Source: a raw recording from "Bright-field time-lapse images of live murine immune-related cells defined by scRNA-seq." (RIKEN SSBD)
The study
The depositors filmed single live mouse cells in bright field, then isolated each with an automated cell picker and assigned its type by single-cell RNA sequencing. One set covers three cell lines (T cell, leukemia, hematopoietic progenitor); the other covers primary peripheral blood mononuclear cells (CD4+ T, CD8+ T and B cells).

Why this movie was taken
It is one of many recordings that pair a live cell's appearance with its sequencing-defined type; it was not chosen for any event. It shows one primary CD8+ T cell. Greyscale transmitted light, Nikon Ti2-E inverted microscope, 20x objective, one focal plane; there is no reporter, and brightness is optical contrast that depends on focus. 30 frames, 1 min apart, 0 to 29 min. The field is 32 x 32 µm, enlarged 4x (bicubic) to 0.08 µm per pixel, so real sampling is 0.32 µm; contrast is fixed and no frames were dropped or averaged. The crop appears re-centred on the cell (inferred), so travel cannot be read and other objects may shift. No treatment, stimulus or control is recorded; medium, temperature and substrate are unknown.

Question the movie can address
What do the cell's outline, size, internal texture and surroundings look like over 29 min, and does any of it change?

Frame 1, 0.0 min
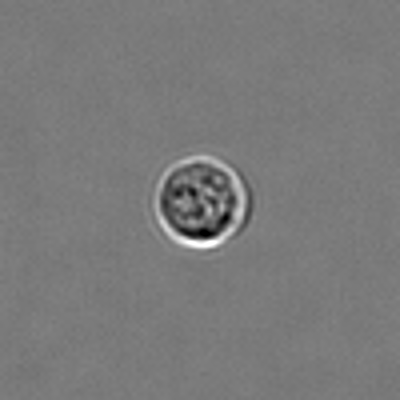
A single CD8+ T cell from mouse blood sits alone and rounded, in the shape expected of a circulating lymphocyte with no partner or adhesive cue. It spans roughly 6 to 7.5 µm, depending on where in the bright rim the membrane is placed, which fits a small, probably resting cell rather than an enlarged, dividing blast. In such cells, the nucleus fills most of the volume and leaves a thin shell of cytoplasm holding a few mitochondria, lysosomes and the centrosome. The mottling inside is therefore probably mostly clumped heterochromatin, with some overlying organelles; without a label the two cannot be separated.

Beneath the membrane, an actin cortex tied to it by ezrin-family proteins normally keeps a lymphocyte round under tension. Chemokine or antigen-receptor signals loosen and reorganise that cortex, so the cell polarises, crawls or spreads. Here the outline is smooth and closed, with no lamellipodium, uropod or blebs, and no neighbouring cell lies within the field. The contrast is stronger along one side, but this may be optical and is not evidence of polarity.

With no recorded stimulus, the movie asks whether the cell holds this state for 29 min or changes shape, size or texture. An intact outline is compatible with viability but does not prove it.

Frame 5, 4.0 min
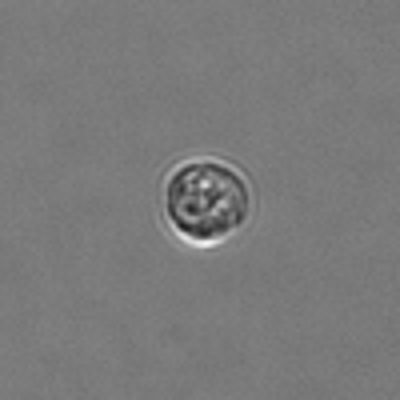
The CD8+ T cell's outline fluctuates without committing to a polarised shape. By 1 min one flank has flattened and the outline is somewhat angular; at 2 min the cell is slightly longer along a different axis, and by 4 min it is nearly round again at about the same size. No protrusion or uropod persists. One possibility is that actomyosin tension varies locally around the cortex, indenting and releasing it within a minute or two. Alternatively, a loosely attached, not quite spherical cell may be rolling and showing different profiles.

The internal mottling also rearranges between successive minutes, too thoroughly to follow individual features. Organelle movement and nuclear turning could contribute, but rotation of the whole cell would do the same. The weaker rim contrast at 4 min suggests a change in focus or height too, so the new texture is not evidence of chromatin remodelling or activation.

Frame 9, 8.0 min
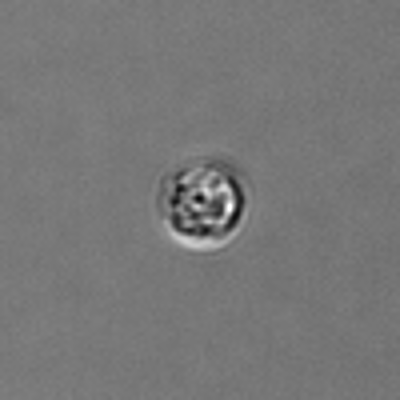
The CD8+ T cell stays rounded and unpolarised through 7 min, with no lasting flattening, leading edge or uropod, so nothing suggests it has begun to crawl or spread. Its interior, however, looks different every minute. Chromatin in living nuclei typically diffuses only a fraction of a micrometre in that time, so chromatin movement alone is unlikely to reshuffle the whole pattern. Organelles can travel that far, but turning of the nucleus or the whole cell, or a shift in focal height, would explain such a global change more simply. A nearly round cell could turn with little change in outline.

The rim changes gradually over the same minutes. Its bright band weakens along one flank, a dark crescent shows just inside it at 6 and 7 min, and by 8 min the crescent forms the edge there while the internal contrast sharpens. A drift in the height of the cell relative to the focal plane fits this better than a change in the cortex. At 8 min another flank, where the rim passes from bright to dark, looks beaded with a faint fringe outside it; the cell may have tilted, or its cortex may be ruffling there. The dark body looks slightly smaller, but the rim has blurred too, so this is not evidence of volume loss or early apoptosis. Whether the uneven margin persists will help separate these.

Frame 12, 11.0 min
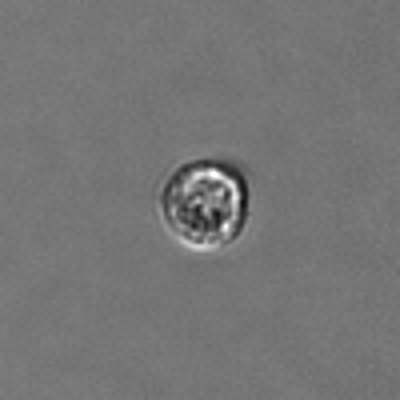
The CD8+ T cell's uneven margin does not last, which argues against a progressive process such as apoptotic shrinkage or blebbing. By 9 min the outline is nearly round apart from a shallow indentation on one flank. At 10 min it is angular, with a blunt corner on one side, and by 11 min it is smooth again, with the dark body back to about its earlier breadth. These brief deformations resemble the flattening at 1 min, and none grows into a leading edge or uropod. Uneven cortical tension or rolling of a slightly irregular cell could each explain them.

Coarse clumps at 9 and 10 min give way at 11 min to finer mottling, bordered on one side by a bright arc just inside the dark rim. Thin cytoplasm beside an off-centre nucleus might look like this, but a similar arc lay along the same flank at 8 min over a different interior, and a B cell in the same dataset shows one when its rim turns from bright to dark. Directional optical shading at a changed focal height is therefore the likelier cause. Chromatin is unlikely to decondense within a minute, so a different view or focal level of the same nucleus probably explains the finer mottling.

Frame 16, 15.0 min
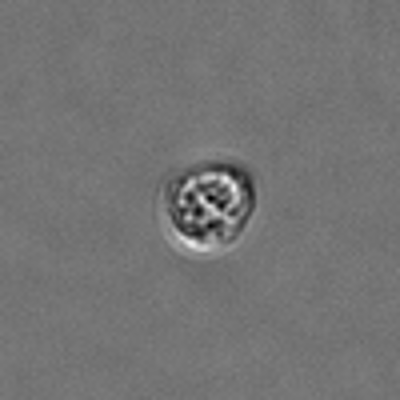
The CD8+ T cell keeps deforming and recovering without polarising. At 12 min one flank looks ragged, with faint fringes outside it, much like the uneven margin at 8 min; by 14 min the margin is continuous again and the cell is slightly elongated. At 15 min it is angular, with one straightened side, and about a quarter longer than wide. Small ruffles or microvilli moving through the focal plane could roughen the edge, as could tilting. At both 8 and 12 min, however, the ragged stretch lies where the rim passes from bright to dark and the margin is faintest, so weak contrast may be enough. Recovery within two minutes again argues against progressive blebbing, and overall size is little changed.

Discrete dark spots, a little under 1 µm across, stand out from 13 to 15 min. Mouse nuclei typically cluster pericentromeric heterochromatin into chromocentres of about this size, so some spots may be those, although lysosomes or mitochondria are possible. Their size is also not far above the finest grain this image can render, and none can be followed securely.

The arc inside the rim returns on the same side while the interior changes, as expected of directional optical shading rather than of an off-centre nucleus.

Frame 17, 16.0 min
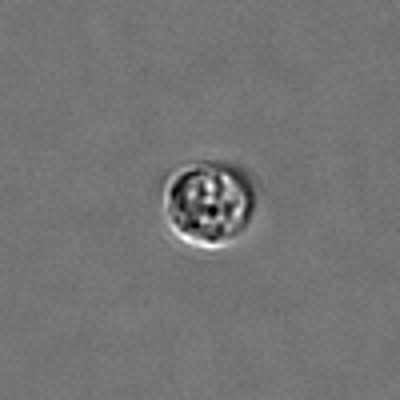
The CD8+ T cell is nearly round again within a minute: the flank that was straight at 15 min now curves smoothly, and the cell keeps a similar breadth of about 7 µm with no protrusion. A cortex under tension would round up a local flattening like this, but a slightly irregular cell that tumbled could also turn its flat face out of profile.

The several dark spots at 15 min are replaced by one prominent spot near the centre, with others toward the margin. In interphase nuclei, chromocentres usually keep their relative positions over minutes, and turning in the image plane would preserve their spacing. If they are chromocentres, tumbling out of the plane or a change in focal height is therefore more likely than rearrangement within the nucleus. Mobile organelles remain possible. The rim is crisper in places, so focus probably contributes, while its similar bright-dark asymmetry again favours optical shading over cell polarity.

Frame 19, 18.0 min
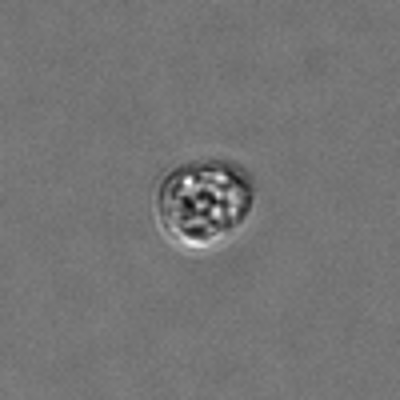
The CD8+ T cell deforms again without polarising. Its outline is still close to round at 17 min, but by 18 min one flank has flattened and meets a blunt corner, making the cell slightly broader in one direction, by about half a micrometre at most. Nothing extends beyond that corner as a lamellipodium. The flattened flank is the one that was straight at 15 min. A freely tumbling cell should present a flat face in varying directions, so its return to the same place favours a local feature of the cortex or of a weak attachment. That flank also lies near where the rim passes from bright to dark, so poor edge contrast may exaggerate it.

At 17 min a dark spot with a bright surround lies about 1.5 µm off-centre, toward one flank. It may be the central spot from 16 min, displaced by whole-cell turning or, if it is a lysosome or similar granule, by transport along microtubules. By 18 min no such isolated spot is recognisable and several coarse clumps occupy the middle. Because the rest of the pattern changes too, turning or a change in focal height explains this more simply than one organelle moving, but the spot cannot be followed securely.

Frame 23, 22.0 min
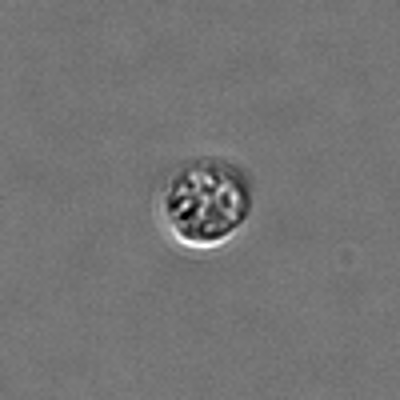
The CD8+ T cell stays mildly elongated without polarising. It is about 1.2 times longer than wide from 18 to 22 min, and its longer axis shifts only modestly between 18 and 19 min, by roughly 15 to 40 degrees depending on how the margin is drawn. One flank is straight at 21 min. At 22 min the flank that flattened at 15 and 18 min is flat again and meets a blunt corner, but no leading edge or uropod follows. Repeated flattening in one place argues against free tumbling and fits a local cortical or attachment feature better. The long axis also lies roughly along the line from the bright to the dark margin, which stays fixed, so directional shading may account for part of the elongation.

Dark patches lie near the same flank at 21 and 22 min. If they are the same chromocentres or organelles, the cell turned little in that minute, but the rest of the pattern changes and they cannot be matched securely. An oval bright ring about a darker core, new at 22 min, could be a vesicle or a defocused clump. Overall size is unchanged between 21 and 22 min, giving no sign of shrinkage.

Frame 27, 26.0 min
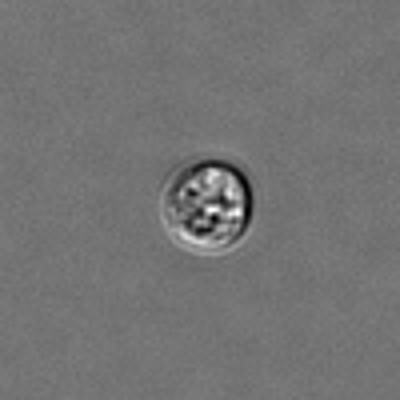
The CD8+ T cell remains a compact, unpolarised lymphocyte. At 24 min one flank is nearly straight or slightly indented, again the flank that flattened at 15, 18 and 22 min; by 25 min it is more smoothly curved, and at 26 min the cell is closer to round without a leading edge or uropod. A local cortical feature or weak attachment could make one place dent repeatedly, whereas a freely turning cell should vary the position; weak edge contrast there may exaggerate it. Overall size varies by only a few tenths of a micrometre, with no trend toward shrinkage.

The oval ring from 22 min is gone a minute later, so it gives no support for a lasting vacuole. Finer mottling at 23 and 24 min gives way to coarse dark clumps. One clump near the middle at 25 min has a possible counterpart at 26 min, but the two interiors resemble each other little more than widely separated minutes do, so this is weak evidence that a chromocentre or organelle stayed in view.

The rim becomes a thick dark crescent with brightness inside it, probably because focal height changed, so it does not show cortical thickening. A faint particle lies about 2 µm from the margin at 23 min, with no visible contact or response.

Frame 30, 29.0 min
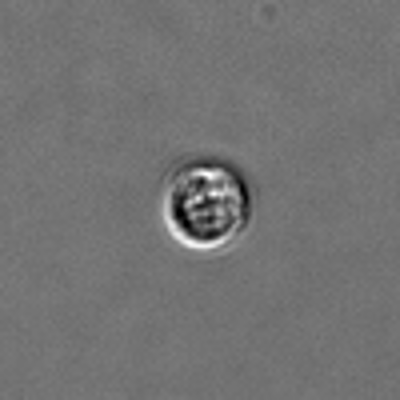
The CD8+ T cell ends the recording compact, about 7 µm across and unpolarised, much as it began, though its profile is now slightly longer than wide and its rim shading one-sided. At 28 min a shallow notch indents one flank, the same flank that flattened at 15, 18, 22 and 24 min, and by 29 min it has largely smoothed, leaving a small step in the outline. Cortical tension acting at a lasting local feature could dent and restore the membrane there, or a fold may have turned out of profile; the fading of the rim at this place may exaggerate either. The surroundings stay free of other cells, and a small particle in view at 28 and 29 min stays far from the cell.

Coarse clumps at 26 min give way to rounded pale patches in a darker network at 28 min, then to another pattern. These patches could be gaps between heterochromatin clumps or overlying organelles, but the thick dark crescent had already faded by 27 min and the opposite edge brightened, so changing focal height probably contributes.

Over 29 min, the cell shows no sustained spreading, growth, shrinkage or blebbing. This is compatible with a resting lymphocyte, but proves neither quiescence nor viability, and the deformations may be active, passive or partly optical.

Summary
A circulating T cell is usually kept round by a tensed actin cortex tethered to its membrane by active ezrin and moesin [PMC7073024], around a nucleus that fills most of the cell. Without chemokine, antigen or adhesive cues it generally stays unpolarised. This CD8+ T cell had no other cell in contact and was about 7 to 8 µm across throughout, which fits a small lymphocyte rather than a blast.

Its profile fluctuated mildly. One flank flattened at 1 min and the margin looked ragged at 8 and 12 min. From 15 min a single flank flattened or notched repeatedly, at 15, 18, 22, 24 and 28 min, with rounder profiles between, as at 16 and 26 min. None of this grew into a lamellipodium, uropod or persistent bleb. Free tumbling should move a flat face around, so the repeated position suggests a local feature of the cortex or of a weak attachment. The flank also lies near where the rim passes from bright to dark, so optics may exaggerate it.

The internal mottling, probably heterochromatin with overlying organelles, changed almost every minute. That is too complete for chromatin diffusion; turning of the nucleus or cell, organelle movement and focal shifts are likelier, but the movie does not separate them.

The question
The movie answers the question partly. It shows clearly that the cell's outline stays compact, with no sustained change in size and no contact with another cell; 0, 16 and 29 min show this best. Its profile was nearly circular at first and often about 1.2 times longer than wide later, part of which may be optical. Another CD8+ T cell in the same dataset threw out broad protrusions and at one point was nearly twice as long as wide, so crawling of that kind would have been visible here. The internal texture differs in every frame: successive minutes resemble each other hardly more than widely separated ones, which is also true of a round B cell in the dataset. The continuous bright rim of the first minutes becomes one-sided by 8 min and stays so, as in other cells of the dataset, so focal height contributes. Small apparent narrowings, as at 8, 10 and 12 min, coincide with a blurred rim and do not last. Faint particles pass after 20 min without visible contact. Activation state, viability and migration across the dish cannot be judged.

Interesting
1. One flank of the CD8+ T cell flattens and recovers several times after 15 min. This could reflect a weak spot or attachment in a contractile cortex without a polarity signal, or partly the loss of edge contrast there. Confidence is moderate for the recurring shape change and low for the cause. Blebbistatin or latrunculin, fixed-cell controls and faster three-dimensional imaging of a membrane dye would separate these.

2. The interior rearranges between minutes while the outline changes little. Tumbling out of the plane or nuclear rotation could do this, but allowing for turning in the image plane does not make successive interiors match reliably. Confidence is high that the pattern changes, low that turning is the cause. A DNA dye with mitochondrial and surface labels in z-stacks would show which compartments turn together; fixed cells would reveal the focus contribution.

3. The margin becomes beaded or ragged at 8 and 12 min, then recovers. Both times the ragged stretch lies where the rim fades from bright to dark, so weak contrast or tilting may be enough; ruffles or bundled microvilli passing through focus remain possible. Confidence is low. High-resolution imaging of F-actin and ezrin, with an annexin V control for early apoptosis, would test it.

